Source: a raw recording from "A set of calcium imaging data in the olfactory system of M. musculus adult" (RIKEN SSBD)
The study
The collection uses in vivo two-photon GCaMP imaging of sensory neurons, their axon terminals in olfactory bulb glomeruli, and mitral/tufted cells, to compare activity during nasal airflow and during odors at several dilutions.

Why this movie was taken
It is one of many odor recordings, not chosen for what it shows. A living, tracheotomized adult mouse expresses GCaMP3 (brighter when calcium rises) in mitral/tufted cells; the signal is inferred to come from dendrites in glomeruli. Artificial sniffing has an inferred 0.6 s cycle (about six frames). Odor: valeraldehyde 1:100 (read from the file label) for 12 s; onset near 55 s, hence end near 67 s, is inferred from other trials, not recorded. Both panels show the same 274 x 24 µm strip, 0.66 µm per pixel. Top: fluorescence, gray. Bottom: dF/F against the 48-53 s mean; black no change, red +30%, yellow +80%, white +150% or more, blue -25%, cyan -50%. Frames are 0.095 s apart, each averaging 3 scans, covering 48.0-75.9 s of an 81 s recording. The 4 µm blur hides fine detail; the detector offset is not subtracted, and motion and bleaching are uncorrected.

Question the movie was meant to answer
Does calcium signal in this strip change around the odor exposure or with the sniff cycle, and if so where, when and in which direction?

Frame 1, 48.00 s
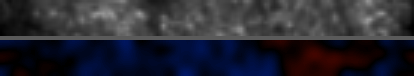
Mitral and tufted cells, the output neurons of the olfactory bulb, send apical dendrites into glomeruli, and this strip probably runs through those dendritic tufts. In the mouse generally, each glomerulus collects axons from sensory neurons expressing one odorant receptor. Those axons release glutamate onto the tufts, while periglomerular and short-axon cells inhibit or shape the response. Dendritic calcium, reported by GCaMP3, therefore reflects excitation balanced against inhibition. Airflow alone can also drive some sensory neurons, which is why artificial sniffing matters here; valeraldehyde, expected near 55 s, will test which tufts are excited, suppressed or indifferent.

At 48 s the odor is not yet expected, and the neuropil is in its resting, sniffing state. Patchy GCaMP3 fluorescence, with dimmer gaps, fits tangled dendrites of uneven density and labelling, though brightness alone does not rank their activity. Calcium is not uniform relative to the baseline mean: one domain roughly 70 µm across, about glomerulus-sized, sits modestly above it, while much of the neighbouring neuropil lies slightly below. These tufts may be at different points of sniff-driven or spontaneous activity, but a single frame cannot separate that from noise or slight tissue movement.

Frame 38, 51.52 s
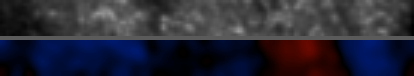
Still before the expected odor, most of these tufts are already following the artificial sniff. Calcium in the central tufts, the tufts beside the end group and the tufts at the far side of the fluctuating domain rises and falls together every 0.6 s, by about 6-7% either side of baseline. Texture displacement at this rhythm is under 0.1 µm, so tissue movement is an unlikely source. Airflow alone is known to lock sensory axons and mitral/tufted cells to the sniff [PMC7378796], so these dendrites probably receive rhythmic glutamate before any odor arrives. The end group shows no such pulse.

The domain raised at 48 s behaves differently. Its sniff pulse is too weak to separate from its other fluctuations, and instead its calcium wanders over seconds: about 10% above baseline near 48.2 s, 8-10% below by 50.3 s, then back to about 10% above by 51.4 s, across some 50 µm. Its return in nearly the same place suggests dendrites sharing one glomerulus, driven by slow spontaneous input and local inhibition. At 51.5 s the tufts on both sides are low mainly because they are in a sniff trough.

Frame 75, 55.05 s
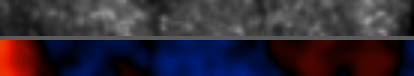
Tufts at one end of the strip have abruptly taken up calcium, possibly the first sign of odor-driven excitation. They were at baseline at 54.95 s and had shown no sniff pulse at rest; by 55.05 s, one-sixth of a sniff later, GCaMP3 fluorescence there is up by 35-40% at the edge, fading over about 25 µm. The dim neuropil itself brightens while the surrounding texture stays put, so tissue movement is an unlikely cause. Sensory axons reached by valeraldehyde may be releasing glutamate onto these dendrites, but the onset time is inferred, and a spontaneous or airflow-driven burst remains possible.

Elsewhere the resting pattern continues. The fluctuating domain dips to about 10% below baseline near 52.1 s, then drifts within about 9% of it. The central tufts, their neighbours toward the end and the tufts on the domain's far side keep pulsing with the sniff up to 54.9 s. At 55.05 s the domain and its far-side tufts sit about 5% above baseline, no more than at earlier moments, so they give no sign of odor yet. The central tufts are 8% low in one of their usual sniff troughs, not inhibited.

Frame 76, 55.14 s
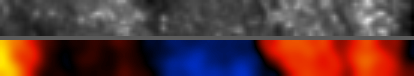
Two more groups of tufts now fire strongly, one frame after the end group, as expected if one inhalation carried valeraldehyde to all their sensory axons. The end group climbs from about 40% to 80% at the edge. The previously fluctuating domain and the tufts on its far side jump together from about 5% to 35-40%, across some 90 µm. That is several times any resting sniff peak, so ordinary airflow drive is an unlikely cause. The end group's earlier start suggests stronger or more sensitive receptor input there.

Such a fast, shared rise probably reflects glutamate depolarizing many dendrites at once and opening calcium channels. In other work, spillover and electrical coupling synchronize cells of one glomerulus. The domain stops abruptly at a dim gap in the neuropil, probably a glomerular border. Beyond it, the central tufts are about 12% low, no deeper than their usual sniff troughs, so there is no sign of inhibition, while those nearer the end group reach about baseline. Only later sniffs can exclude an unusual airflow burst.

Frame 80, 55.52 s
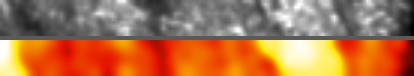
The tufts are now recruited in sequence, probably because their glomeruli receive differently timed or differently strong sensory input. The two early groups keep rising: the end group passes about 150% at the edge, and the domain's larger part climbs from 40% to nearly 150% at its brightest by 55.43 s, then levels off. Its adjoining part peaks near 65% by 55.33 s and falls to about 45-50%, so these neighbours, separated by a dim gap, are probably two glomeruli.

The tufts beside the end group join at 55.24 s and level off near 40%. The central tufts stay low until 55.24 s, then climb to about 45% by 55.52 s, late rather than unresponsive. Their whole 70 µm brightens almost together, arguing against a wave spreading from neighbours. At rest, the central tufts, those beside the end group and the domain's adjoining part peaked nearly together in each sniff, so the resting sniff phase does not explain this delay. Weaker axonal input or early periglomerular inhibition could.

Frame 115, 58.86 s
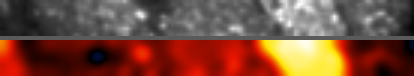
The glomeruli now pulse strongly with each sniff and part ways while odor is presumably still flowing: one group of tufts stays strongly excited and the others relax at different rates. Calcium in the main core swings between peaks of about 145% and troughs near 100% every 0.6 s; its peaks ease only to 135% by 58.38 s, within unchanged borders. Outlasting several sniffs, this response makes valeraldehyde far likelier than a single airflow burst.

On successive sniffs the central tufts' peaks fall from 75% at 56.19 s to about 40%, and those beside the end group from 50% to 28%, so both relax gradually. The end group declines to about 35% at its edge. The domain's neighbour reaches about 75% on the sniffs of 55.90 and 56.57 s, then weakens with every sniff from 57.14 s, peaking at only 10% at 58.86 s, which strengthens the case for separate glomeruli. Odor has also spread the groups in time: the neighbour peaks about 0.1 s before the main glomerulus, which leads the central tufts and those beside the end group by about 0.2 s. Better-matched sensory neurons probably reach threshold earlier in each inhalation.

Bleaching would not be so selective. Receptor adaptation, or GABA from periglomerular cells curbing axonal release and dendritic firing, probably quiets the weaker glomeruli, while stronger receptor drive may sustain the main domain.

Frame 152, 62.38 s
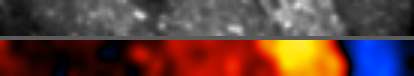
The neighbouring glomerulus now switches from excitation to suppression, while the main one beside it stays active. Its tufts average about 16% below baseline by 60.00 s, then sink slowly to 23% at 62.38 s. That is deeper than their resting sniff troughs, and their sniff pulse, 7% at rest and larger in odor, almost vanishes. These dendrites have therefore lost the sniff-driven calcium they had before odor. The texture stays in place as it dims, arguing against movement, and bleaching would not stop at the glomerular border.

The switch is not a fixed response to this odor: in three repeat recordings of the same strip, this glomerulus still averages 40-60% above baseline at 60-62 s. Short-axon cells driven by the active glomerulus may be inhibiting these tufts; local periglomerular GABA is another possibility. Sensory neurons desensitized or silenced after their early burst would remove both odor and airflow drive, which fits the missing pulse. The movie cannot separate these.

The main core keeps pulsing, its peaks easing from about 135% to 123%, and the end group subsides to about 15% at its edge, probably through adaptation. The central tufts pulse around 24%, a weak but sustained response. Those beside the end group pulse between baseline and 10-15%, so their lows are sniff troughs.

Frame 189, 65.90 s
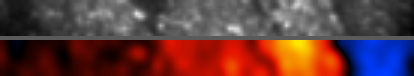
Each sniff still drives the main glomerulus, but more weakly as it adapts, while its neighbour stays suppressed and nearly pulse-free. Calcium in the main core swings with the 0.6 s rhythm; its peaks fall from about 112% to 92% and its troughs from about 73% to 59%, within unchanged borders. This probably reflects continuing receptor adaptation or less glutamate release from sensory axons.

The neighbour averages 20-24% below baseline, and its far margin also drifts to about 10% low. Suppression has not eased as the main glomerulus weakened, so it does not simply scale with that one neighbour's calcium. Inhibition recruited by glomeruli outside the strip, slow GABA signalling, or persistently reduced axonal input could sustain it.

The central tufts pulse between about 8% and 30%, again peaking roughly 0.2 s after the main glomerulus; their low at 64.38 s is an ordinary sniff trough. The tufts beside the end group keep a similar late pulse, from about -5% to 10%, around a mean only slightly above rest. The end group subsides almost to baseline, ending its excitation before the presumed odor offset.

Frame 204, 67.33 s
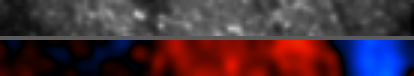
The main glomerulus loses its sustained excitation abruptly, consistent with valeraldehyde leaving near the inferred offset. Its core peaks with the sniff at 66.19 s (90%) and 66.85 s (82%), with troughs near 50% at 66.00 and 66.57 s. After the last peak, calcium falls through the usual trough level and keeps falling, to about 23% by 67.33 s, when it should have begun to rise again. Reduced glutamate release probably lets the dendrites repolarize and clear calcium, although one weak sniff is still possible.

Until then, the tufts pulse clearly with the 0.6 s sniff, but not in step. The central tufts peak near 30% at 65.81, 66.47 and 67.04 s, with lows of about 6-10% at 66.19 and 66.76 s. The main core is high during those lows, leading the central tufts by about 0.2 s in every cycle, which matches their later recruitment at onset. The tufts beside the end group share the later timing.

The neighbour stays about 20-25% below baseline without rebounding, so its suppression outlasts the main glomerulus's sharp fall, at least briefly.

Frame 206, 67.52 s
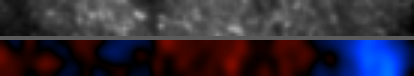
The main glomerulus is shutting down almost completely, as expected if valeraldehyde has stopped driving its sensory axons. Calcium in its core falls from about 23% to 15% and then 5% above baseline in 0.19 s, while the dendritic texture stays in place. Its next sniff peak was due near 67.45 s and did not come, which makes an ordinary trough or sniff variation an unlikely explanation. The central tufts, usually high when the main core is low, now sink with it, from about 17% to 7%, although that is no lower than their earlier troughs. Such a rapid fall probably combines loss of glutamate input with calcium extrusion, and lingering GABA may hasten it.

The neighbour remains about 25% below baseline, so its suppression does not require concurrent strong activity in the main glomerulus. The main glomerulus's margin facing it dips slightly below baseline, perhaps an early undershoot or suppressed dendrites no longer masked by bright ones; only later sniffs can tell. The end group and adjoining tufts stay near baseline.

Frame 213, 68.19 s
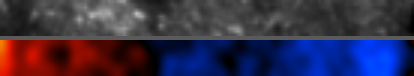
The map of activity reverses: tufts excited late in the odor fall below rest, while the end group, quiet for the last few seconds, becomes active again. Calcium in the main glomerulus drops below baseline first, from the margin facing the suppressed neighbour, and settles about 15% low. The central tufts hold near 10% until 67.71 s and cross by 67.90 s, keeping their later timing. The margin's dip was therefore the start of a wider undershoot, probably from lingering GABA or reduced sensory drive. The neighbour stays about 25% low.

The end group's edge jumps to about 20-30% by 67.62 s, dips near 68.00 s, then reaches about 40% on average and nearly 60% at its brightest by 68.19 s, roughly one sniff later. The tufts beside it dip near 68.00 s and then rise to about 10%. The end group showed no sniff pulse before odor, so this is a new response rather than a return to rest. Release from inhibition, a stronger response to airflow, or sensory neurons recovering while a little odor remains in the nose could cause it; its tie to odor offset remains inferred. Opposite changes across a stable texture argue against movement or bleaching.

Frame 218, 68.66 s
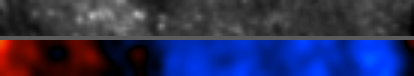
Sniffing drives the end group and the tufts beside it again, while the rest of the strip sinks into post-odor suppression. Calcium at the end edge averages 39% at 68.19 s, peaks near 52% at 68.28 s, then falls to about 26%. The tufts beside it peak near 14% at 68.28 s, dip just below baseline by 68.57 s and begin to recover. Their troughs at 68.00 and 68.57 s are one sniff apart, as in the 0.6 s pulsing they showed before and during odor, which makes sniff-driven input the likely cause; release from inhibition could make these dendrites more responsive.

The central tufts share no such rise: they sink from about 8% to nearly 20% below baseline by 68.57 s and stay there, deeper than any resting sniff trough. Loss this fast is not bleaching. They may have lost sensory drive or still receive inhibition. The main glomerulus deepens slightly, to 17-20% below baseline, while its neighbour holds near 25%, so suppression now spans three groups with different odor responses, hinting at a shared cause.

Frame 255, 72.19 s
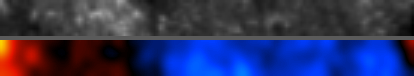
Post-odor suppression persists for several sniffs in most of the strip while the end group develops a strong new sniff response, so these tufts are not returning to rest together. Calcium at the end edge pulses every 0.6 s, its peaks growing from about 55% to 78% and its troughs from about 36% to 46%; before odor it showed no pulse. The tufts beside it pulse in step, from about 5% up to peaks that grow from 19% to 29%, larger than at rest. Release from inhibition, stronger airflow drive, or recovering sensory neurons still meeting traces of odor could explain this build-up.

The central tufts deepen to about 23-25% below baseline and their sniff pulse shrinks to under 2%, from more than 6% at rest. The main glomerulus stays 18-20% low and its neighbour about 23% low, both without a detectable pulse. For the neighbour and central tufts, suppression is thus loss or near-loss of the resting sniff drive, more than a passing trough. Adapted sensory neurons would produce that. Sustained inhibition of the dendrites is also possible; in one study, blocking GABA-B receptors left odor-evoked suppression of these cells in place [PMC8578712], so presynaptic GABA-B alone is not a favoured explanation. The stable texture and opposite trends argue against movement or bleaching alone.

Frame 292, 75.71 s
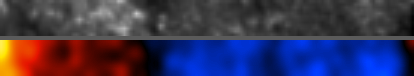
The bulb output network is still out of rest almost 9 s after the presumed odor offset, although the central tufts are starting to recover. Averaged over whole sniffs, their calcium climbs from about 23% to 17-20% below baseline, mostly after 75 s, which bleaching alone cannot explain and which fits waning inhibition or recovering sensory drive. The main glomerulus and its neighbour ease by only 1-3 points, to about 17% and 20-21% low, and neither regains a sniff pulse.

The end group keeps gaining calcium with every sniff: its edge peaks rise from about 78% to 104% and its troughs from about 46% to 60-70%. The tufts beside it pulse in step between about 7% and 32%, with a mean that rises only from 18% to 20%. These tufts therefore not only follow the sniff but respond to it more strongly than before odor, probably through disinhibition, stronger airflow drive or lingering traces of odor. Slow spontaneous activity would not track the 0.6 s rhythm this closely.

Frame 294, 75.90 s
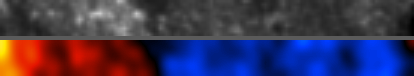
The output network keeps its divided post-odor state, with no clear further recovery in this last 0.19 s. The end group's edge averages about 70%, near a sniff trough, with its brightest part still above 90%, while the central tufts, main glomerulus and neighbour remain roughly 15-21% low. The tufts beside the end group dip to 8% at 75.80 s, then climb to 16%, the start of a sniff rise due at this time.

Over the whole movie, tufts in this strip respond in both directions around the presumed odor period: the main glomerulus is excited for about 12 s, its neighbour switches early to suppression, and the central tufts respond late and weakly. Suppression and the end group's overshoot both outlast the presumed offset by over 8 s, favouring slow inhibition or lasting changes in sensory drive, although slow drift may contribute. Sniff-linked pulsing is clear: it is present at rest in most groups, grows and separates in phase during odor, disappears from the main glomerulus and neighbour and nearly from the central tufts, and appears newly in the end group. Three repeat recordings show the same onset, offset and opposite after-effects but not the neighbour's early switch. Without a valve record or a blank trial, they still cannot prove that valeraldehyde caused these changes.

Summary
Mitral and tufted cell dendrites receive glutamate from sensory axons in glomeruli, where local interneurons restrain them; GCaMP3 reports the resulting calcium. Before odor (48-54.95 s), most tufts pulse together with the 0.6 s sniff by 6-7%, while the main glomerulus drifts slowly and the end group is flat. At 55.05-55.14 s the end group, then the main glomerulus and its neighbour are excited, and the central tufts join by 55.52 s. The groups then diverge. The main core pulses between about 100% and 145% on early sniffs and adapts to 50-90%. The end group decays almost to baseline by 65.90 s, and the central tufts keep a weak late pulse. The neighbour weakens sniff by sniff from 57.14 s, lies 16% below baseline by 60.00 s and almost stops pulsing. Between 66.85 and 67.52 s the main glomerulus shuts down, then undershoots; the central tufts follow. These three groups stay 15-25% low to 75.90 s, with little or no sniff pulse, while the end group develops a strong sniff pulse, its edge peaks reaching about 100%. Lasting inhibition or altered sensory drive could explain this divided state.

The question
Answered for this strip, apart from proof of cause. Calcium changes around the presumed odor period in both directions: it rises across the strip at 55.05-55.52 s, stays high longest in the main glomerulus and falls at 66.85-67.52 s. The neighbour is suppressed from about 59 s; the main and central tufts are low from about 68 s, while the end group rises. Calcium also follows the sniff cycle: at rest in the central tufts, those beside the end group and the neighbour; during odor most strongly in the main glomerulus (about 20% either side of its mean); after odor in the end group and the tufts beside it. Three repeats of this recording agree on onset (54.8-55.1 s), offset (about 67 s) and sniff coupling. No blank trial or valve signal was available, so the link to odor remains inferred.

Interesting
1. The neighbour switches from excitation to suppression, and almost loses its sniff pulse, while the main glomerulus stays active. In three repeats it stays excited until offset and only then is suppressed. The switch is therefore variable; sensory neurons silenced early by strong drive, or stronger lateral inhibition in this trial, could do it. Imaging its sensory axons and dendrites together, with short-axon cells silenced, would separate these.

2. After the presumed offset, three groups are suppressed for over 8 s and largely lose sniff drive, while the end group, silent at rest, pulses with each sniff. Repeats show the same split. Adapted sensory neurons (a 30 s odor mainly adapts the periphery [PMC4585128]) or lasting inhibition could explain the suppression; presynaptic GABA-B alone is less likely, since blocking it left mitral/tufted suppression in place [PMC8578712]. The end group may be disinhibited, or very sensitive and responding to residual odor. Blank trials, longer recordings and lower concentrations would test this.

3. Odor separates the sniff phases: groups that peak nearly together at rest come apart, with the main core leading the central tufts and those beside the end group by about 0.2 s, and the neighbour leading slightly while it responds. Repeats show the same order, with central lags of about 0.1 s. Stronger receptor drive may reach threshold earlier in each inhalation. The order is clear, the mechanism a guess; recorded airflow and several concentrations would test it.

